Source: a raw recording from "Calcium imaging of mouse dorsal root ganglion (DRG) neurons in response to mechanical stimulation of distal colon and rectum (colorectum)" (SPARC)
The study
The authors record DRG sensory neurons while the attached colorectum is stimulated mechanically (distension, mucosal shear) and then chemically (acidic hypertonic solution, inflammatory soup), to characterise colorectal afferents and locate them among the ganglia.

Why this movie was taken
It is one of many recordings, not selected for its content, and may be uneventful. It shows the L6 DRG of a male mouse (23.8 weeks, saline group), ex vivo and still connected to the colorectum, in widefield. VGLUT2 sensory neurons express GCaMP6f (brighter when calcium rises). The file name indicates mucosal shear, fluid flow along the colorectal lining (20-30 ml/min in the record); onset times are not recorded. Top: fluorescence as deposited, reduced in size. Bottom: same field, aligned, showing each spot's rise over baseline relative to its surroundings (black none, white 5%), lightly smoothed in space and time. It hides field-wide changes; focus shifts, movement or drifting debris can light it up, and rings or crescents are probably dust. The 178 frames are one in 11 of 1949, so brief events can be missed. No time stamps (complete recordings in this series last about 30 to 35 s); scale not recorded. Only a small share of a ganglion's neurons serve the colon.

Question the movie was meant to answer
Do any neurons in this ganglion change their calcium signal during mucosal shear, and if so, which, where and when?

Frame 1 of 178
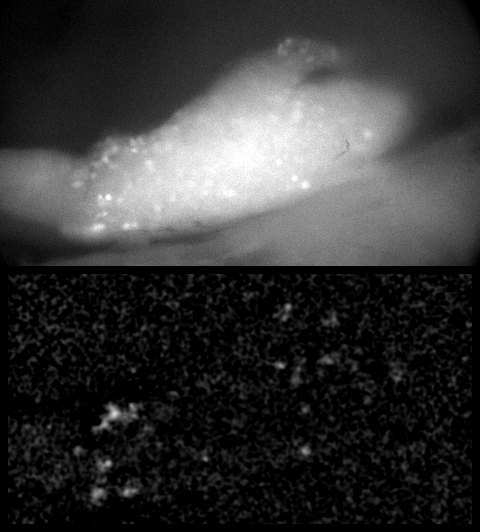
This L6 dorsal root ganglion holds the cell bodies of sensory neurons whose peripheral axons run to the body, with a small share reaching the colorectum, and whose central axons enter the spinal cord. When flow shears the colorectal lining, it can deform afferent endings and open mechanically gated channels. Spikes that travel up the axon and invade the soma open voltage-gated calcium channels, and GCaMP6f brightens as calcium enters, then fades over hundreds of milliseconds or longer as calcium is cleared. The experiment asks whether any VGLUT2 neurons here report that shear.

At this moment the ganglion shows many resting somata, resolved as small bright spots over diffuse fluorescence from out-of-focus cells and axons. They are clearest where the ganglion narrows toward an attached nerve or root and in a small lobe on the opposite part of its margin. Resting brightness alone does not mean firing; it may reflect more indicator, higher resting calcium or better focus.

Several spots are modestly above baseline, most strongly in a patch of crowded somata near the narrow end. Because they largely coincide with already bright cells and are scattered across the ganglion, a slight focus offset or early bleaching is as plausible as activity. No shear response can be claimed yet.

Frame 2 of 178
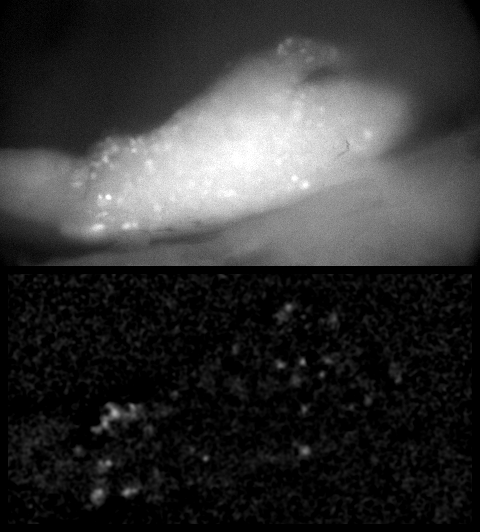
The ganglion is close to steady over this interval, probably about a fifth of a second, and no neuron shows a convincing calcium transient. The crowded somata near the narrow end, the pairs below them and the cells in the marginal lobe stay modestly above baseline, with the crowded patch slightly dimmer. GCaMP6f can stay bright this long after a burst of spikes, so persistence alone does not exclude earlier firing. However, the raised signal in the patch now follows curved cell edges rather than filling whole somata, and several separated groups share it, which favours a small focus or position offset.

Two small somata in the broad part of the ganglion, toward the marginal lobe, stand out a little more than before. They could be starting to take up calcium, but neighbouring cells there also look slightly sharper, so better focus is at least as likely. A rise that grows and then decays in these cells alone would support firing.

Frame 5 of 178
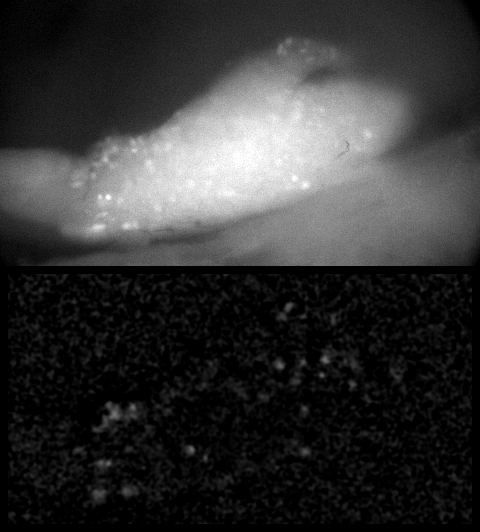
One neuron in the middle of the ganglion, on the side away from the marginal lobe and toward the narrow end, is probably taking up calcium. Its signal is barely above background at first, then climbs over roughly half a second into a compact, soma-sized spot, and the same cell looks slightly brighter in the raw fluorescence. A small adjacent spot fades meanwhile, so the rise is not a shared sharpening, although a local focus change remains possible. If real, the rise would fit a few spikes invading the soma, whether evoked by shear or spontaneous. A second, weaker rise appears below the marginal lobe, only in the latest moment, so it is unproven.

The crowded somata near the narrow end and the groups below them dim together. Such shared decline fits settling focus or bleaching better than synchronous calcium clearance. Of the two small somata flagged earlier, one has faded and the other merely persists, which leaves them without clear evidence of firing.

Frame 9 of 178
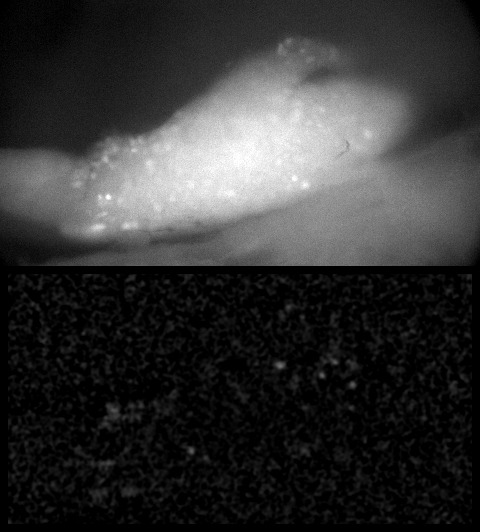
The neuron in the middle of the ganglion now seems to be clearing calcium. Its soma-sized signal holds near its peak for a few tenths of a second, then weakens without quite reaching background. A rise over about half a second followed by a similarly gradual decline fits a short burst of spikes that ended, with pumps and buffers lowering cytosolic calcium. This strengthens the case for firing, but the crowded somata near the narrow end, the groups below them and the marginal lobe dim over the same period, so settling focus or bleaching may account for part of the fall.

Below the marginal lobe, one small soma stays modestly raised while several neighbours fade or flicker. Another, toward the broad end, becomes slightly more distinct and persists. These differences suggest local changes, possibly weak calcium entry, but they remain close to the background fluctuation. With no known flow onset, none of these cells can be called shear-responsive.

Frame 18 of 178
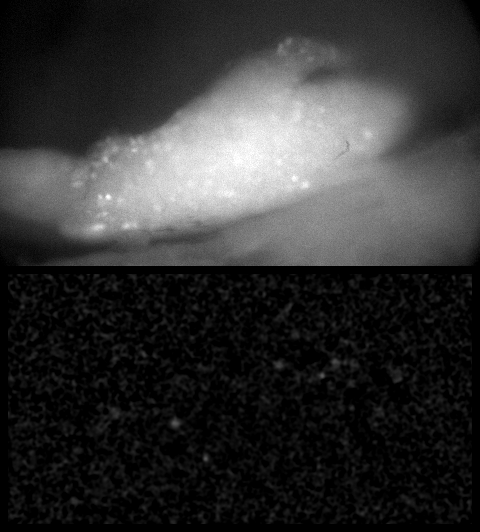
A different soma, between the crowded somata near the narrow end and the middle of the ganglion, may now be taking up calcium. It is barely above background one sampled moment, then a compact, soma-sized spot by the latest, roughly a fifth to two fifths of a second later. Such a steep rise in one cell, while the crowded somata nearby keep fading, fits spikes invading that soma better than a shared focus change, but one bright moment needs a decay to confirm it.

The earlier neuron in the middle falls to a faint trace within about half a second, lingers there for most of a second, and has nearly reached background at the end. A fast fall with a slow tail still suits a brief burst followed by calcium clearance. The small spot beside it appears late and is already weakening, so it remains doubtful.

Below the marginal lobe, the persistent soma stays raised for over a second, then dims while its neighbours flicker, possibly slow calcium clearance. These scattered, unsynchronised changes look more like sporadic activity than a common shear response, though flow onset is unknown.

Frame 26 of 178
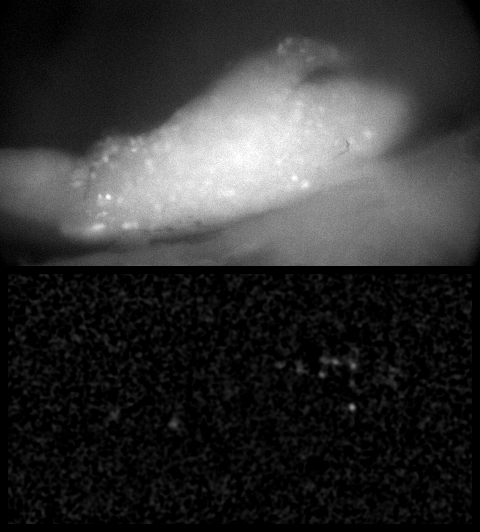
The neuron between the crowded somata and the middle of the ganglion now appears to complete a calcium transient. Its soma-sized signal grows for several tenths of a second, holds, then fades to a faint trace, supplying the decay that the single bright moment lacked. A short burst of spikes followed by calcium clearance fits well, although the change is small. The doubtful spot beside the earlier mid-ganglion neuron disappears early on, without a matching response.

Toward the broad end, a compact spot brightens steadily over about a second and is still rising. It could be a soma accumulating calcium during continued firing, but it lies against the dark fibre, which now covers less of the tissue, so uncovering of a resting cell is at least as plausible.

Below the marginal lobe, one soma drops abruptly while several neighbours appear and change pattern together. That shared switch favours slight movement or refocusing over independent firing, and no coordinated shear response is established.

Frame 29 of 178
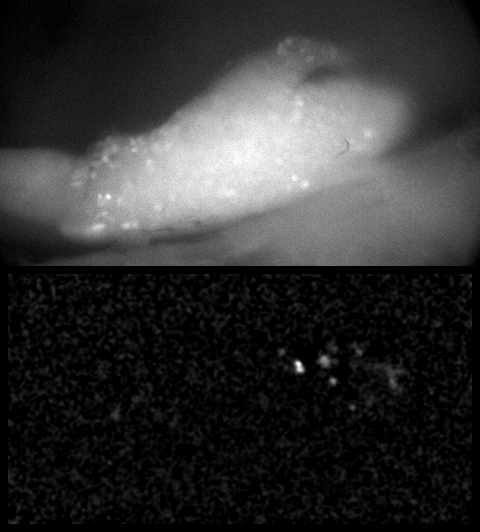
One soma, or two touching somata, just below the marginal lobe now gives the strongest calcium signal so far, and it starts just as the whole ganglion is jolted. All its parts shift together by roughly 4% of a soma's width within one or two sampled moments. In two other shear recordings of this ganglion a similar jolt comes at nearly the same point, so it probably marks the flow starting and tugging the tissue. The soma brightens by about 7% against its surroundings over half a second, most steeply at first. Shear-evoked spikes invading one or two neurons would begin at this moment.

Movement is a serious alternative for the same reason. A sideways shift this small should hardly change the cell's brightness, but a tilt or depth change could. A neighbouring spot toward the broad end grows more slowly and another appears below it, while adjacent spots fade and merge, as expected if some somata come into focus as others leave it. The diffuse patch farther toward the broad end is too irregular to be one soma.

The spot against the dark fibre fades as the fibre's outline changes, which favours covering and uncovering over firing. A later decay without neighbours rearranging would strengthen the case for activity.

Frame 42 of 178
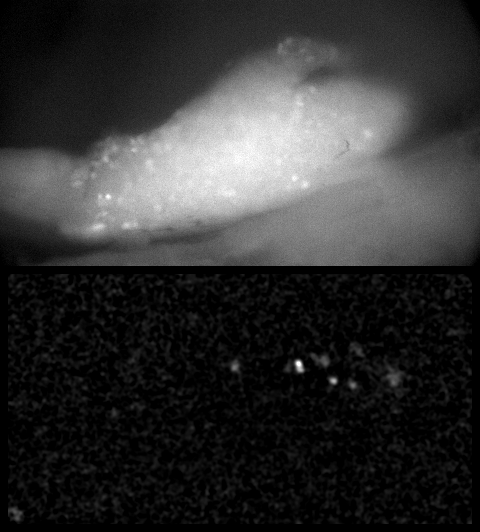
The soma, or touching pair, below the marginal lobe now holds its raised signal for about two seconds instead of clearing calcium, at about 9 to 10% above its surroundings. GCaMP6f should fade noticeably over this time after a single short burst, so the plateau points to continued firing or to a lasting shift in tissue position. The ganglion does stay displaced after its earlier jolt throughout this interval, so a tilt held by steady flow remains possible.

Cells toward the broad end follow different courses. The nearest broad neighbour persists, then dims and breaks up; a compact soma below it strengthens over the first second, then holds; another beyond it emerges midway and remains, while one lower down appears briefly and is lost. Separate neurons adapting or being recruited could do this, as could local tilt. Several spots near the lobe look sharper in the raw view, and a late signal arises outside the ganglion, both of which keep movement in play.

A soma-sized rise also develops late nearer mid-ganglion, possibly another neuron taking up calcium. The narrow end stays quiet, so any response is regional, and its link to shear remains unproven.

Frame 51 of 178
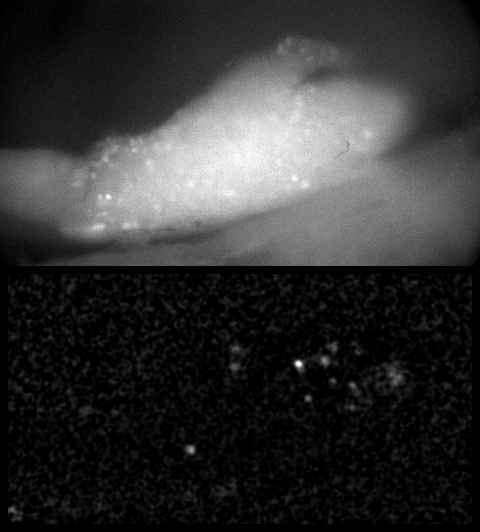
The neuron that fired a brief burst at the start, on the side opposite the marginal lobe and between mid-ganglion and the narrow end, is probably taking up calcium again. Its soma emerges from background and strengthens to about 5% over roughly a second, at exactly the site of the first rise, and a compact cell brightens there in the raw fluorescence. Because its neighbours stay unchanged, spikes invading this one soma explain the rise better than tissue movement. It begins about three seconds after the jolt that probably marks the flow starting, so a delayed shear response is possible, but a cell that was already active before the jolt may simply be firing spontaneously. No decay has been seen yet.

Below the marginal lobe, the bright pair separates: one part stays high while the other fades, which favours two touching neurons with different calcium courses, though a small shift could mimic this. The ganglion is sliding back toward its earlier position meanwhile. The compact soma toward the broad end dims steadily as a small spot nearby grows. The soma nearer mid-ganglion strengthens, then weakens into two faint spots, so a clean transient is less certain there.

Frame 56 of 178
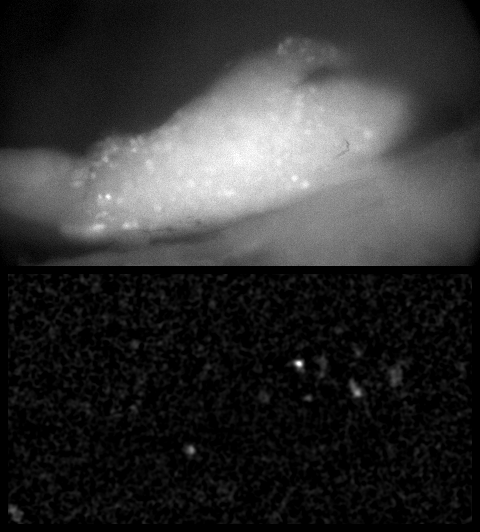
The neuron between mid-ganglion and the narrow end, on the side opposite the marginal lobe, holds its calcium signal instead of clearing it. It flickers slightly but shows no steady decline over about a second, so repeated spiking fits better than one brief burst. A small lasting position change remains possible. The brightest soma below the marginal lobe also stays near its peak, which again implies continued firing if the signal is calcium.

Toward the broad end, a faint site strengthens over roughly half a second into an elongated signal. Two touching somata could be taking up calcium, but the shape is not clearly that of one cell and the diffuse patch beyond it weakens as it rises, so local tissue shift is just as plausible.

The paired mid-ganglion spots fade to background within about half a second, and the compact soma and the nearest neighbour of the brightest cell also dim. Such gradual losses could be calcium clearance, but blurring of that neighbour into a smear favours movement there. No shared shear response appears.

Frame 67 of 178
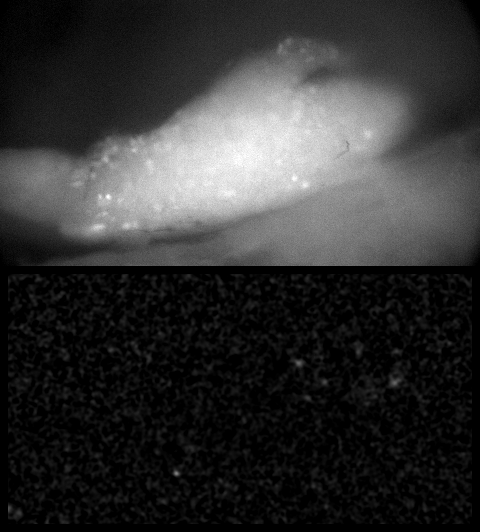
The neuron between mid-ganglion and the narrow end now appears to clear its calcium, supplying the missing decay. Its soma loses about two thirds of its signal over roughly two seconds and ends as a faint trace, not yet at background. This rise, plateau and gradual fall fits a spike train that stopped, making it one of the better candidates here.

The brightest soma below the marginal lobe fades too, slowly at first and then more steeply, from nearly 10% above its surroundings to about a third of that in roughly two seconds. Calcium clearance after firing ends could explain this, and most of the ganglion's displacement had already relaxed while the signal was still high, which counts against simple sideways movement. However, the elongated signal and the smeared neighbour toward the broad end fade almost together with it, and somata there look blurrier. A change of tilt or focus is therefore about as likely.

A tiny spot emerges near the ganglion's margin, beyond the first neuron, as that neuron begins to fade, and strengthens to about 4%. It is only about 60% as wide as the other cell, so it is either a small neuron or a partly focused one taking up calcium, or a bright fleck. If the jolt marked flow starting, nothing comparable marks it stopping here.

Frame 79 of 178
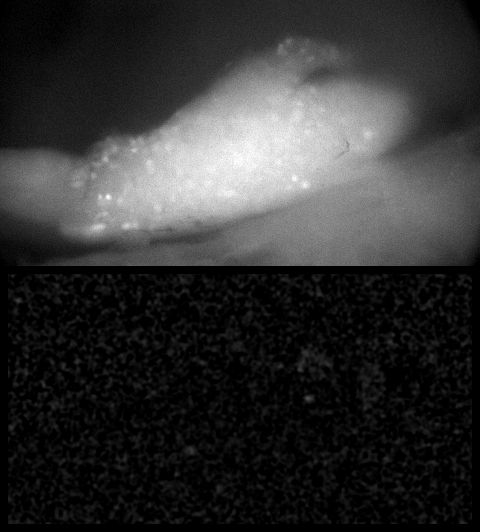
The ganglion is moving back toward baseline over these two seconds or so, with no neuron showing a clear new calcium transient. The soma below the marginal lobe keeps only a weak, flickering remnant that bends into a crescent and finally spreads into a diffuse patch across several cells. Calcium clearance in one neuron should dim a fixed, soma-sized spot, so this change of shape strengthens the case for tissue shift or refocusing; somata there also look sharper again in the raw fluorescence.

At the edge of the broad end, a signal peaks early and is lost within about a second. No distinct soma is evident there, so movement of the margin explains it better than firing.

The tiny spot near the opposite margin lasts well over a second, then fades to background; a weak calcium rise in a small or partly focused neuron is possible. One small soma below the lobe persists and becomes slightly clearer, perhaps from low-rate firing, but the change is close to noise. No shear response emerges.

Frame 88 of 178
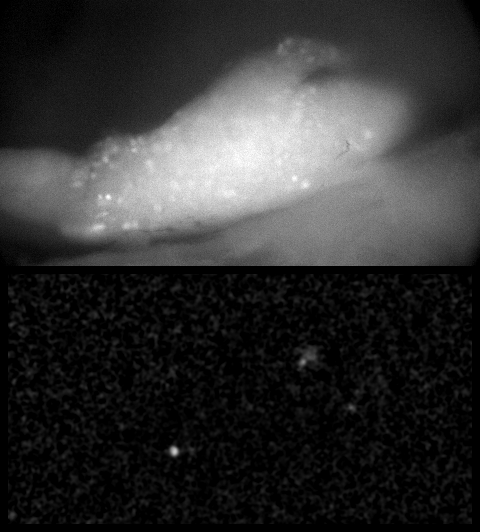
A single neuron between the crowded narrow end and mid-ganglion is probably taking up calcium, now the cleanest candidate in the recording. Its signal goes from background to a faint spot, climbs steeply to about 7% and peaks within about a second, then stays high for roughly half a second. The site remains fixed, round and soma-sized, and a faint cell is visible there in the raw fluorescence. The ganglion barely shifts meanwhile, so spikes invading one soma fit better than a broad tissue movement. The weak spot beside it, about two cell widths away, is the neuron that twice rose and fell earlier; it is faintly raised again and dips as this cell climbs. The stepwise climb suggests repeated spikes adding calcium faster than it is cleared; a decay would strengthen this. It comes about ten seconds after the jolt that probably marks the flow starting, which is late for a direct shear response.

Below the marginal lobe, the diffuse patch brightens and partly condenses around one small spot. Its irregular, changing outline still favours movement or refocusing, though one neuron within it could be active. The small soma below it fades. A weak late spot lies against the dark fibre, where uncovering is likely. One isolated riser does not establish a shear response.

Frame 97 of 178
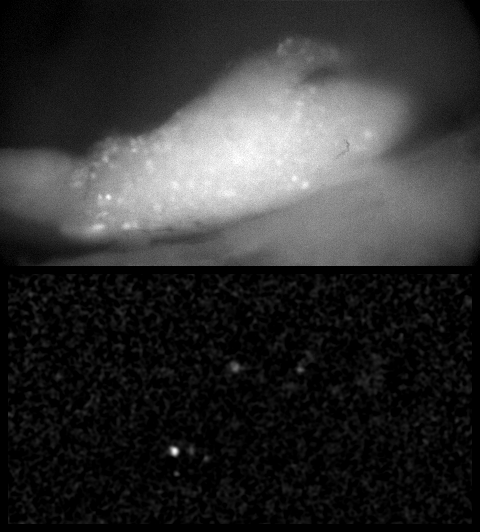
The neuron between the crowded narrow end and mid-ganglion keeps its calcium high, rising a little further over roughly a second and a half instead of clearing it. GCaMP6f would normally fade noticeably in that time after one short burst, so continued spiking is likely. Its outline stays fixed and soma-sized, which argues against drift, though a small lasting focus change is not excluded. The weak spot beside it is the neuron that rose and fell earlier, now modestly raised for a third time. Two tiny spots appear only at the end, and both are at sites that lit before: one near the margin where the tiny spot rose and faded, the other the doubtful spot beside the earlier neuron. Recurrence at fixed sites suggests cells that fire intermittently, though both are still weak.

A second site, in mid-ganglion on the marginal-lobe side, emerges and strengthens over about a second and a half. It is where a soft rise came and went before, so the same, slightly deeper neuron may be taking up calcium again, or the same spot may be sensitive to local focus.

Below the lobe, the diffuse patch shrinks and changes shape, still favouring movement. The two rises begin well apart, so no common shear onset is evident.

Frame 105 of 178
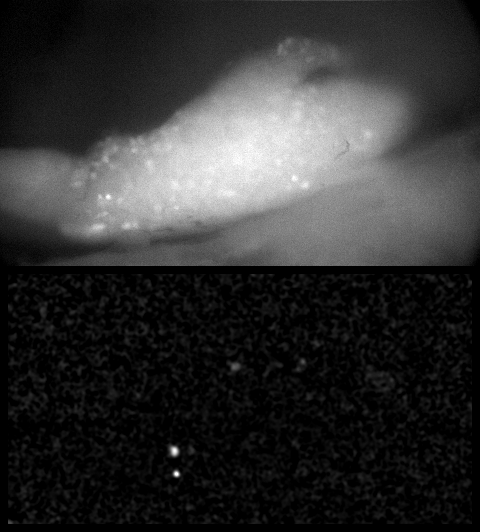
A second neuron on the side opposite the marginal lobe is probably taking up calcium, close to the neuron that is already active and nearer the ganglion's edge. The tiny spot that lit and faded here earlier now climbs steeply for about a second, to roughly 8% above its surroundings, and then goes on rising more slowly. A small, distinct cell stands out there in the raw fluorescence, about 60% as wide as the first neuron. Lighting twice at the same site fits a small neuron that fires repeatedly better than a particle drifting past. The other tiny spot disappears, so the two did not share a focus change.

The first neuron keeps its calcium high, now for nearly four seconds, which suggests continued spiking. The second starts well after it, so a shared trigger with different thresholds is possible, but so is independent firing.

The soft mid-ganglion spot weakens a little. Below the lobe, two touching spots brighten together for about half a second, then fade, as does a fainter one nearby; brief firing or slight movement could do this. The diffuse patch toward the broad end becomes ring-like, which favours drifting debris over a neuron. Shear remains an unproven cause.

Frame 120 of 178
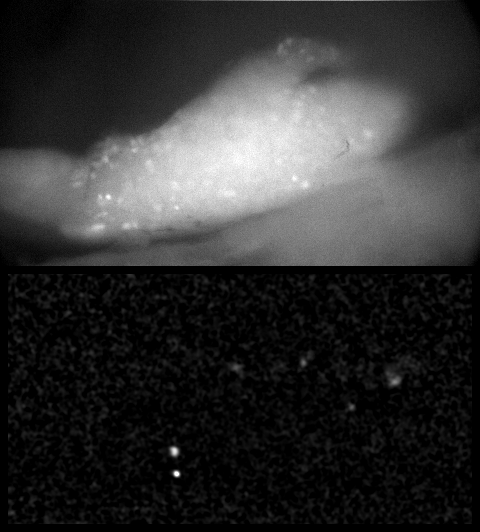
The two neighbouring neurons on the side opposite the marginal lobe both keep their calcium raised for nearly three more seconds. The first is only slightly dimmer, while the one nearer the edge is still brightening slowly, to about 12% above its surroundings, and remains a small, distinct cell in the raw fluorescence. GCaMP6f would normally fade well within this time after one brief burst, so sustained spiking is the likeliest cause if these signals are calcium, with the edge cell's entry still slightly outpacing its clearance. That would fit slowly adapting afferents or ongoing spontaneous discharge. The neuron beside the first, which had lit weakly for a third time, fades away while both persist. This argues against a shared focus change, but their missing decay leaves a small lasting shift possible.

Toward the broad end, the ring-like patch gradually condenses into a brighter spot with a diffuse halo. No distinct soma is evident there, so movement or debris still fits better than firing. A late spot lies beside the dark fibre, where uncovering is likely. The mid-ganglion and lobe-side spots only flicker. Shear remains unproven as the cause.

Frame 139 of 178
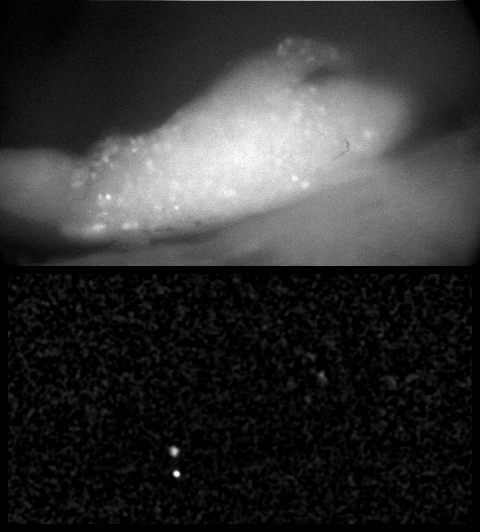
Two neighbouring neurons on the side opposite the marginal lobe still hold their calcium high, now for roughly ten seconds in the first and seven in the one nearer the edge. The first has slipped to about a fifth below its peak, while the second wavers slightly around 11 to 12% above its surroundings. Calcium entry must nearly balance clearance if these signals are calcium; tonic firing at a fairly steady rate would do that. A small lasting focus change could also hold a signal up, but the two cells now follow different courses, which a shared shift would not produce. The edge spot is compact enough that a fluorescent fleck is not excluded, although it lit and faded at this same site before.

The rest of the ganglion quietens. The soft mid-ganglion spot flickers, brightens again for about half a second and is then lost within another second, which could be calcium clearing from a deeper neuron. The broad-end patch shrinks, dims and ends as faint arcs, supporting movement or debris there. Below the lobe, weak spots appear and vanish at changing positions, with no sustained rise. The pair's persistence during this decline argues against a ganglion-wide shift, but does not identify shear as its cause.

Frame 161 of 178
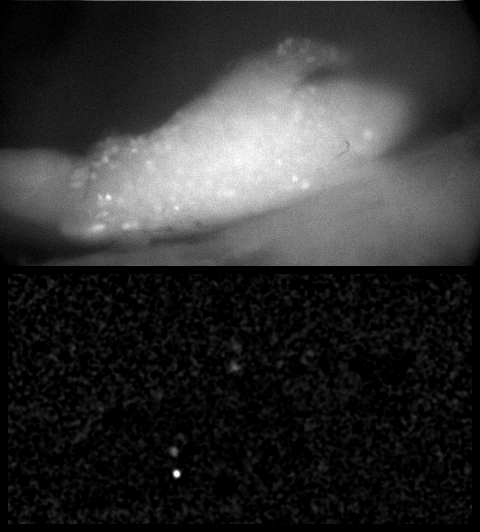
The first of the two neighbouring neurons, the one farther from the edge, is slowly losing calcium, while the edge one brightens a little further, to about 14% above its surroundings. Over roughly four seconds the first soma dims in place from about 7% to 4%, much slower than GCaMP6f fades after spiking stops abruptly, so a falling firing rate fits better, as in an adapting afferent. Slow focus drift could also do this, but the edge cell's opposite course argues against a shift shared by both.

Early in this interval the whole ganglion makes a second, smaller jolt, opposite in direction to the first and about 21 seconds after it. Other shear recordings of this ganglion show a similar, weaker return about 20 seconds after their own first jolt, so it may mark the flow stopping. The first neuron's decline runs through it without a break. Just as it happens, the soma between the crowded narrow end and mid-ganglion that fired once early on lights faintly again, for about a second and a half. A response to flow ending is possible, but so is a slight change of focus.

In mid-ganglion, on the marginal-lobe side, the soft spot returns to its earlier site over about a second, holds and then weakens. A deeper neuron firing again could explain it, though no distinct cell is resolved there. Weak spots toward the broad end only come and go.

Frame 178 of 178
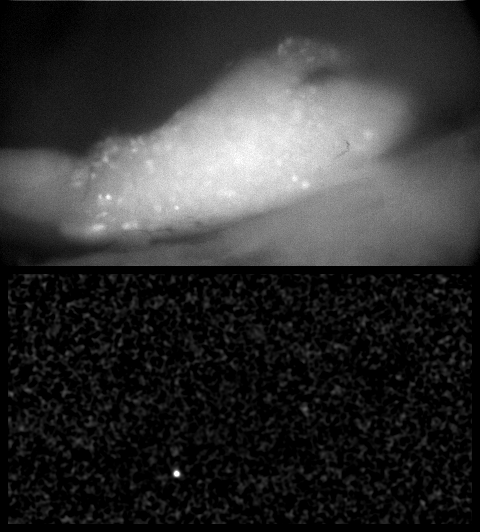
The neuron farther from the edge finishes clearing its calcium. Its soma holds for the first half second to a second, then fades in place over about two seconds until it barely exceeds background, at about a quarter of its peak. This completes a steep rise, long plateau and slow decline over roughly 18 seconds, as expected if sustained firing gradually wound down. Slow focus drift could imitate the fall, but this is now the best-supported neuronal response here.

The edge spot stays near 14% above its surroundings, the highest it has reached, about 15 seconds after it began to climb and without visible decay. Tonic discharge of a small neuron is the simplest reading, given that the same site had lit and faded earlier, but a fluorescent fleck or lasting focus change remains possible. The soft mid-ganglion spots fade at different times, the smaller one first, so neither shows a clean transient.

Overall, a few neurons on the side opposite the marginal lobe probably changed their calcium at separate times. Two of those sites were active before the first jolt of the ganglion, the likeliest sign of flow starting, and the longest responses began about ten seconds or more after it. Spontaneous activity is therefore at least as likely as a shear response, but the recording cannot decide.

